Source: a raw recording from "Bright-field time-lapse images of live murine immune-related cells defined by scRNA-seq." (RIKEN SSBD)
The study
Single live mouse cells were filmed in bright field, then isolated by an automated cell picker and profiled by single-cell RNA sequencing, which gave each cell its type. One set covers three cell lines (T cell, leukemia, hematopoietic progenitor); the other covers primary peripheral blood mononuclear cells (CD4+ T, CD8+ T and B cells).

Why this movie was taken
It is one of many recordings in the primary blood set, pairing a label-free movie with a sequencing-based identity. This cell was typed as a B cell. No treatment, stimulus or control is recorded; medium, temperature and substrate are unknown. Imaging was greyscale transmitted light, Nikon Ti2-E, 20x objective, one focal plane; there is no reporter, and brightness is optical contrast that depends on focus. There are 30 frames, 1 min apart, 0 to 29 min. The field is a 32 x 32 µm crop, enlarged 4x to 0.08 µm per pixel, with fixed contrast and no frames dropped or averaged. The crop appears to be re-centred on the cell (inferred), so travel across the dish cannot be read. Any other cell in view is of unknown type.

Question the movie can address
Do the cell's outline, size, internal texture or optical contrast change over 29 min, and if so, when and how?

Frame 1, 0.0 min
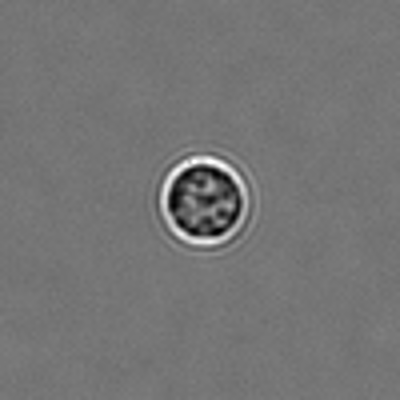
This is a single mouse B lymphocyte from blood, typed by its RNA after filming. A resting B cell is mostly nucleus: dense, clumped chromatin wrapped in a thin shell of cytoplasm holding a few mitochondria and little secretory machinery. Beneath the membrane, cortical actin, tied to it by ERM proteins, holds the surface under tension and supports short microvilli, too fine to resolve here. In other work, antigen or chemokine makes such cells spread, or polarise and crawl with a leading edge and a uropod. No stimulus is recorded here, so the movie asks what an isolated cell does by itself over half an hour, and whether its shape, volume or interior stays steady.

At the start the cell is round and unpolarised, about 6 to 7 µm across, as expected for a small, resting lymphocyte. Its smooth, unbroken edge shows no lamellipodium, uropod or bleb, which suggests even cortical tension and little spreading on the substrate. The mottled interior probably combines chromatin clumps with organelles in the thin cytoplasm, but unlabelled contrast at one focal plane cannot separate them. The cell looks intact, although one frame cannot establish viability, and no neighbour touches it.

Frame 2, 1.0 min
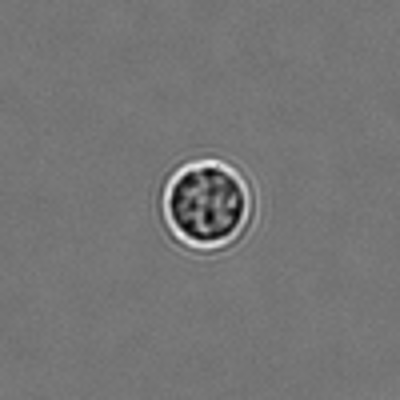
The B cell keeps its size and its round, unpolarised form, but its interior is arranged differently after one minute: the dense patches and paler gaps have moved so much that few can be matched. In cultured human cells, chromatin domains diffuse slowly enough to wander only 0.1 to 0.2 µm in a minute (PMC11227476), so chromatin remodelling is an unlikely cause. More probably, the whole cell turned or rocked on a surface it barely grips, bringing a different slice of nucleus and organelles into the focal plane. Rotation of the nucleus inside a still cell, movement of mitochondria in the thin cytoplasm, or a small focus change could also contribute.

The edge stays circular to within about 0.1 µm, finer than this imaging resolves, so the slight flattening that seems to appear at the upper left is not evidence of a local change in cortical tension. The cell has made no bleb or lamellipodium, and the steady diameter of about 6.5 µm gives no sign of swelling, shrinkage or spreading.

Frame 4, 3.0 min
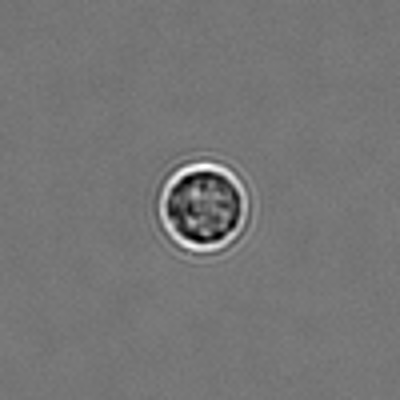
The B cell turns its contents as one body while its outer form holds steady. Much of the pattern seen at 1 min has been replaced, but from 2 to 3 min almost everything stays recognisable and shifts together: a dense patch left of centre, a pale spot above it and pale spots along the lower edge all swing anticlockwise by about 18°. The dark margin just inside the edge turns by the same angle, so the movement includes nearly all the contents. That is strong evidence for a rigid turn in the plane of view, and against organelles or chromatin scattering independently during this minute. The nucleus fills most of a resting B cell, so rotation of the whole cell and rotation of the nucleus within it would look alike here.

The outline stays evenly round and has started neither a bleb nor a polarised front. Cortical tension probably still holds the surface round. Diameter is unchanged, giving no sign of swelling, shrinkage or spreading.

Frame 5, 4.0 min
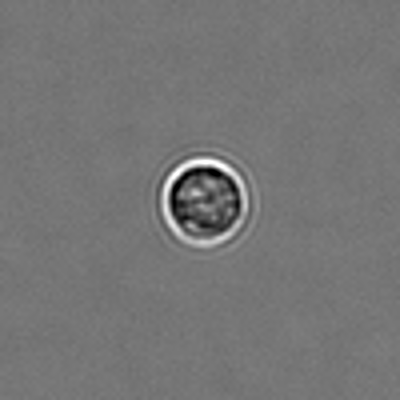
The B cell seems to be turning its contents out of the plane of view while its surface stays round and under tension. A pale patch at the upper left and another at the lower left may persist from 3 min, but the dense patch between them is gone and a dark band now runs from the left edge toward the centre. A simple in-plane turn would keep these features together, so rolling or tilting of the cell, or of its nucleus, fits better, with organelle movement perhaps contributing.

The dark lower margin has also drawn inward, leaving a paler crescent beneath it. This could be a thicker pocket of cytoplasm beside an off-centre nucleus coming into view, but the bright rim is also weaker on that side, so tilt or focus could produce the same look.

The outline is at most slightly taller than wide, too small a difference to call polarisation. No bleb, lamellipodium or clear volume change appears.

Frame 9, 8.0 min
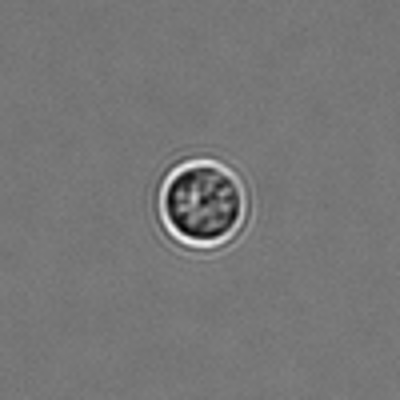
The B cell keeps turning its contents over from minute to minute without changing its rounded form. From 6 to 8 min, a pale spot beside a dense patch may travel together from near the left edge to the centre, by roughly half to one micrometre per minute. If it is the same pair, shared movement in one direction favours slow rolling of the cell or rotation of its nucleus over independent organelle motion. Identity is uncertain because the surrounding texture changes too much to follow.

The pale pocket along the lower edge has gone, and the dark margin there is continuous again. That would fit a cytoplasmic pocket turning out of view, but the brighter side of the rim also shifts from top to lower left, so tilt or focus may explain it.

The outline departs from a circle by no more than about 0.1 µm, too little to call a change of shape. Diameter holds, with no bleb or polarised front: no sign of activation, spreading or swelling.

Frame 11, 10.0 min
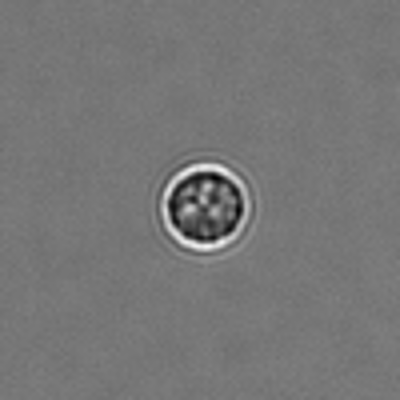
The B cell keeps shifting its contents beneath a surface that stays nearly round. From 8 to 9 min the pale spot and the dense patch beside it stay together, moving about half a micrometre toward the lower edge. Their shared movement supports turning of the cell or its nucleus, but the direction differs from their earlier path toward the centre, so any rolling is more likely wobbling than steady. By 10 min the dense patch has largely faded and several pale spots surround the centre, so the pair can no longer be followed; tilt or focus drift may contribute.

At 9 min a tiny bright spot interrupts the lower-right margin, then is gone a minute later. A peripheral vesicle, a surface fold or a particle touching the cell could explain it, and one frame cannot separate them. The lower margin then looks faintly scalloped, but by less than 0.1 µm, too little to read as membrane folds. No bleb, polarised front or lasting size change follows, so the cell still shows no clear sign of activation or spreading.

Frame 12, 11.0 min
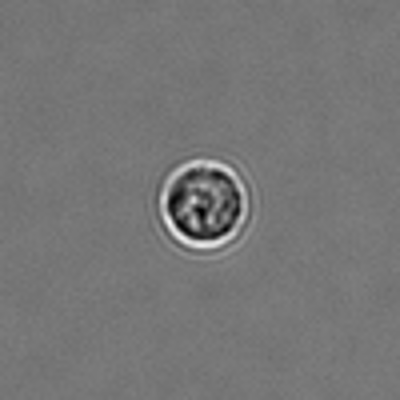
The B cell has rearranged its visible contents again within one minute while holding its size and round form. The separate pale spots around the centre have given way to curved pale and dark bands, with a compact dark wedge just below the centre, and no spot can be matched with confidence. No turn within the plane of view lines the two patterns up, so if the contents moved as one body they tilted or rolled, bringing another level of nucleus and cytoplasm into focus. Chromatin or organelles rearranging in place would have to move unusually fast.

The dark margin is now uneven, thick at the left and weaker at the upper left and top, where the bright rim also dims. An off-centre nucleus turning within the view could do this, as could tilt or focus drift.

The surface shows no bleb, protrusion or polarised front, so the cortex probably still keeps the cell rounded.

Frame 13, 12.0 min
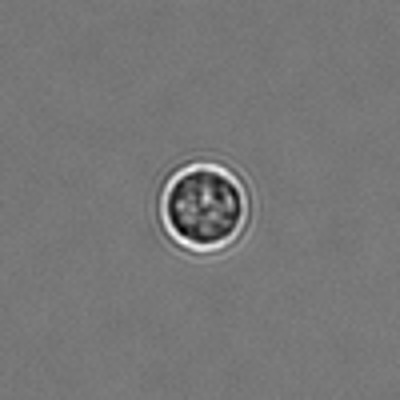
The B cell has again exchanged nearly all of its visible contents within a minute while keeping its round form. The curved bands and dark wedge below the centre are gone; rounded, softer pale patches now fill much of the interior, with a compact dark spot at the upper right. No feature can be paired confidently with one at 11 min, so this interval gives no direction of turning. Near-complete exchange is now the usual outcome of a minute, which fits wobbling of a loosely held cell, or of its nucleus, better than chromatin rearranging in place, but the lower internal contrast means a focus shift may contribute.

The thick dark margin on the left has thinned, with a pale patch just inside it, and the bright rim at the top has recovered. The unevenness at 11 min was therefore transient, more like a passing orientation or focus effect than lasting polarity. Diameter is essentially unchanged and no bleb or protrusion has formed, so there is still no sign of spreading, swelling or shrinkage.

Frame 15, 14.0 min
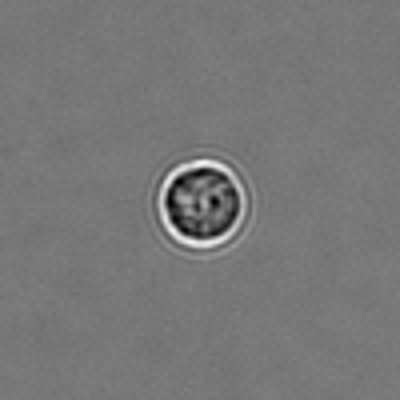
The B cell turns its contents unevenly, with a quiet minute followed by a fast one. From 12 to 13 min the pale spot above the centre, the pale patch near the lower edge and the paler areas at either side stay in place, turning by no more than about 5°. By 14 min most of this pattern has been replaced by a broad pale patch at the left and a compact dark spot just right of centre. That spot may be the upper-right one from 12 min, carried about 1 µm downward, but its identity is uncertain. A pause and then a jump suits a loosely held cell, or its nucleus, rocking between positions better than steady rotation; a focus shift could add to the jump.

At 13 min a tiny notch interrupts the bright rim at the upper right and is gone a minute later, so a small fold or touching particle is possible. The outline otherwise stays circular to within about 0.1 µm, with no bleb or polarised front, and diameter holds.

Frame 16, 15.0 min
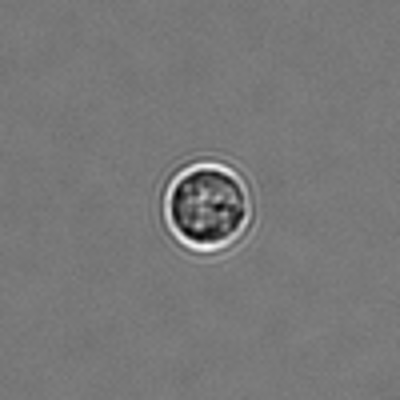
The B cell keeps one dense body almost fixed while exchanging most of the texture around it, which complicates the picture of everything rolling together. The compact dark spot stays about 1 µm right of the cell's centre, now drawn out toward the right edge, while the broad pale patch on the left gives way to scattered small pale spots. If it is the same body, a large roll would have carried it along unless it lay near the turning axis. A slight tilt, a focus shift or organelles moving around a steadier chromatin clump now fit this minute about as well.

The dark margin is broken at the right, where a pale area reaches the dimmer rim, and is thicker along the bottom. This may be a cytoplasmic pocket or vesicle near the membrane, or uneven focus. Diameter holds, with no distinct bleb, protrusion or polarised front.

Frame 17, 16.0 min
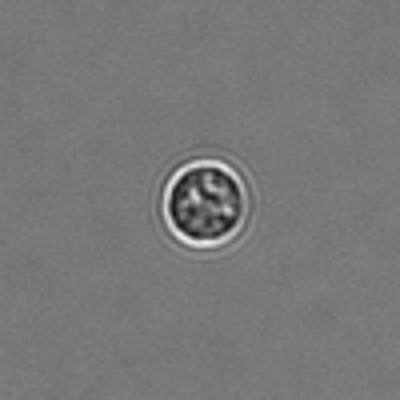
The B cell has exchanged most of its visible contents again, and the dense body that stayed put over the previous minute can no longer be identified with confidence. A curved dark band now runs from above the centre toward the right, between two elongated pale patches. Its right end lies about half a micrometre up and inward from the old dense body, so it may be that body seen at another angle, or a different clump of chromatin or organelles. The previous minute was not a pause for the cell as a whole, because only that one body held its place while the texture around it changed. The hold followed by loss fits a tilt about an axis passing near that body, but chance resemblance or a focus shift could also produce it.

The dark margin has closed at the right and thinned along the bottom, so the apparent pocket near the membrane was transient. The rim on the right, its weakest side since the start, is fainter still, which suggests a slight tilt or uneven focus added to a fixed optical bias. The cell stays round at the same diameter, with no bleb, protrusion or polarised front.

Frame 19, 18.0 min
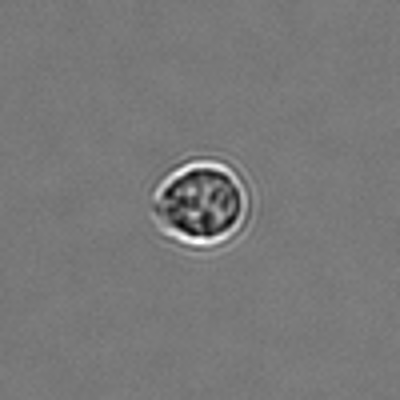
The B cell breaks its symmetry for the first time, changing from round to pear-shaped in about a minute. It is still round at 17 min, but by 18 min its left side tapers into a blunt tip with a thinned rim and low-contrast material, reaching about 1 µm beyond the old edge. The body narrows across that axis from about 6.5 to 6.1 µm, which suggests redistribution of contents rather than swelling.

The cause is open. The cortex may have weakened or detached from the membrane locally, letting contractile pressure push cytoplasm out, but blebs are typically round bulges (PMC9337749), whereas here the whole side draws out into a cone. Actin polymerising into a small pseudopod, an early uropod, or a point tethered to the substrate or a particle would fit that taper at least as well. In other work, lymphocytes begin to polarise this way. Travel cannot be read, so front and rear are unassigned.

A focus shift could dim the rim but would not readily taper one side. Passive rocking alone no longer explains this cell, although the contents' earlier turnover may still be mostly passive.

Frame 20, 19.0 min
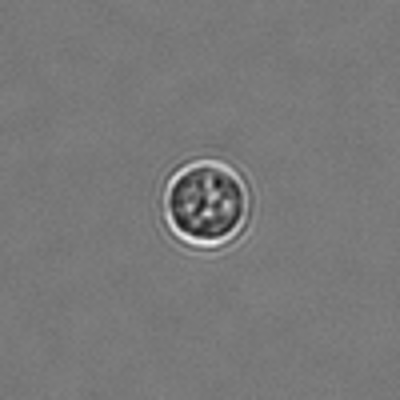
The B cell has lost its pear shape within a minute and is round again, so its break in symmetry was brief. The blunt tip on the left is gone, a continuous dark margin and rim close that side, and the body has widened from about 6.1 to 6.4 µm across the former long axis. Contents probably flowed back as the shape recovered, with no sign of lost volume.

The timing allows a bleb, which in other cells is drawn back over 1 to 2 min as a new cortex forms and contracts beneath the membrane (PMC4632591), but it does not select one. A short-lived actin pseudopod or a tether letting go could look the same, and the cell could have rolled so that the tip now points along the viewing axis. An established front or uropod is now less likely.

The rim does not return to its earlier strength. Its contrast is about a quarter lower than at 17 min, mainly on the left and top, while the lower side is little changed. The cell may have settled at a new height or tilt, or focus may have shifted. Most of the interior has changed too, with a compact dark spot at the upper right and an oblique dark streak left of centre.

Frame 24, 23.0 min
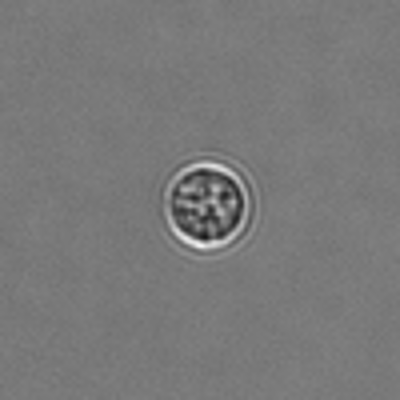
The B cell has held its rounded form for four minutes since losing the pear shape, with no new tip, so the break in symmetry at 18 min now looks like an isolated event rather than the start of polarisation. Diameter is essentially unchanged, which suggests the cortex has regained even tension and the cell lost no obvious volume. This fits a healed bleb, a brief pseudopod or a released tether, and does not separate them.

The contents keep changing almost completely each minute, about as fast as before the tip appeared. Yet at 21 min the interior closely resembles its pattern at 16 min, a dark band between pale patches, turned clockwise by about 30°. If this is the same view, the internal arrangement survived the deformation and came back into sight, as expected if the cell or its nucleus reorients rather than remodels.

The rim stays weaker than before the tip. By 23 min, pale streaks reach the left edge through a weakened dark margin, where the rim is dimmest. The tip arose on this side, but the edge does not bulge, and similar gaps elsewhere have passed, so a cytoplasmic pocket or slight tilt is more likely than a renewed protrusion.

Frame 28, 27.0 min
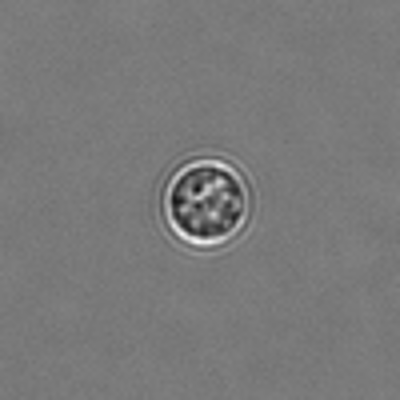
The B cell stays round and keeps its size while its visible contents go on changing each minute, so the pear shape at 18 min remains the only clear break in symmetry. The weakened left margin at 23 min is closed and dark a minute later, supporting a passing pocket or tilt there rather than a new protrusion. At 25 min the right to lower-right edge flattens by a little over 0.1 µm and pale streaks fan across the right half. The fan is gone and the edge nearly round by 26 min, so this was at most slight cortical unevenness or a brief tilt.

At 26 min the interior loses contrast and shows a pale body within a dark ring near the centre; by 27 min a compact dark spot sits at the upper left beside an oblique pale streak. The ring could be a vesicle or a chromatin boundary, but a focus shift could also create it. Rapid recovery of contrast argues against lasting nuclear condensation or loss of contents, and fits continued rocking plus focus variation. The rim, unlike the interior, does not recover: it stays about a third weaker than before the tip appeared.

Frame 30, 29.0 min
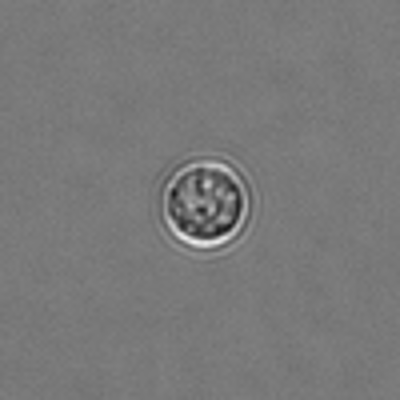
The B cell ends the half hour small, rounded and unpolarised, while its contents are still being exchanged each minute. At 28 min the centre again resembles the views at 16 and 21 min, a compact dark spot just right of centre between pale patches, and the turns needed to align the three views agree with one another. The same face of the cell, or of its nucleus, has therefore probably come back into view, and the pattern outlasted the 18 min deformation. This favours rocking over remodelling, though the match weakens toward the edge and cannot prove it. The dark spots at the upper left at 27 min and below centre at 29 min lie 1 to 2 µm from it and are more likely different chromatin clumps or organelles.

The rim fades at the lower right at 28 min and recovers there by 29, when the left and upper left become the dimmest yet. Tilt or focus would suffice; the outline there stays circular.

Over 29 min, diameter shows no lasting change, and the brief pear shape at 18 min is the only clear deformation. The cell shows no sustained spreading, polarity, swelling or shrinkage. That is compatible with a resting B cell, though shape alone cannot establish its activation state.

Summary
A resting B cell is a large, dense nucleus in a thin shell of cytoplasm, kept round by tension in the actin cortex beneath its membrane. This cell stays about 6.5 µm across from 0 to 29 min, with no sustained spreading or polarity. Beneath that steady surface its visible contents change almost completely in nearly every minute, with two clear exceptions: from 2 to 3 min they turn together by about 18°, and from 12 to 13 min they hold nearly still. The patterns at 16, 21 and 28 min also resemble one another after small turns, as if one face of the cell came back into view. Together with the slowness of chromatin (0.1 to 0.2 µm per minute in human cells, PMC11227476), this favours reorientation of a loosely held cell, or of its nucleus, over remodelling, with organelle movement and focus variation contributing.

The cell breaks symmetry clearly only once. It is round at 17 min, pear-shaped at 18 min with a blunt tip reaching about 1 µm beyond the old edge, and round again at 19 min. A bleb, a brief pseudopod or a tether could each do this. No second tip appears afterwards.

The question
The movie answers this partly. Outline: yes, but briefly; the cell is pear-shaped at 18 min and round at 17 and 19 min. Other departures from a circle are about 0.1 µm, at the limit of measurement, the largest at 25 min. Size: projected diameter shows no lasting change between 0 and 29 min, though volume was not measured. Internal texture: yes, throughout, except for the coherent turn at 2 to 3 min and the quiet minute at 12 to 13 min. Optical contrast: the interior dips at 26 min and recovers by 27; the rim drops by about a quarter at 19 min, just after the tip, and stays weak to 29 min apart from a partial recovery at 28. The movie cannot say how much of the texture and contrast change comes from the cell rather than tilt or focus.

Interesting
1. The tip at 18 min rises and disappears within two minutes. Its tapered form, with the body narrowing from 6.5 to 6.1 µm, is unlike the round bulge of a typical bleb, so a failed attempt at polarity or a tether is as likely. Two of three other B cells viewed from the set change shape much more often, so this cell's quietness is not a general property of B cells there. Filming F-actin and membrane markers every few seconds, with and without myosin inhibition, would help separate bleb from pseudopod.

2. The contents turn in pauses and jumps and seem to return to an earlier view. I am confident of a rigid turn at 2 to 3 min and moderately confident of the return, but not whether cell or nucleus turns. Z-stacks with a DNA dye and a surface-bound bead would separate the two; disrupting microtubules would test a motor.

3. The rim weakens in a step at 19 min, mostly on the left and top, the tip having formed on the left. This could reflect a new height or tilt of the cell, or a change in refractive index, but a focus shift would also do it, so confidence in a biological cause is low. Quantitative phase imaging with a fixed bead as a focus reference would test it.

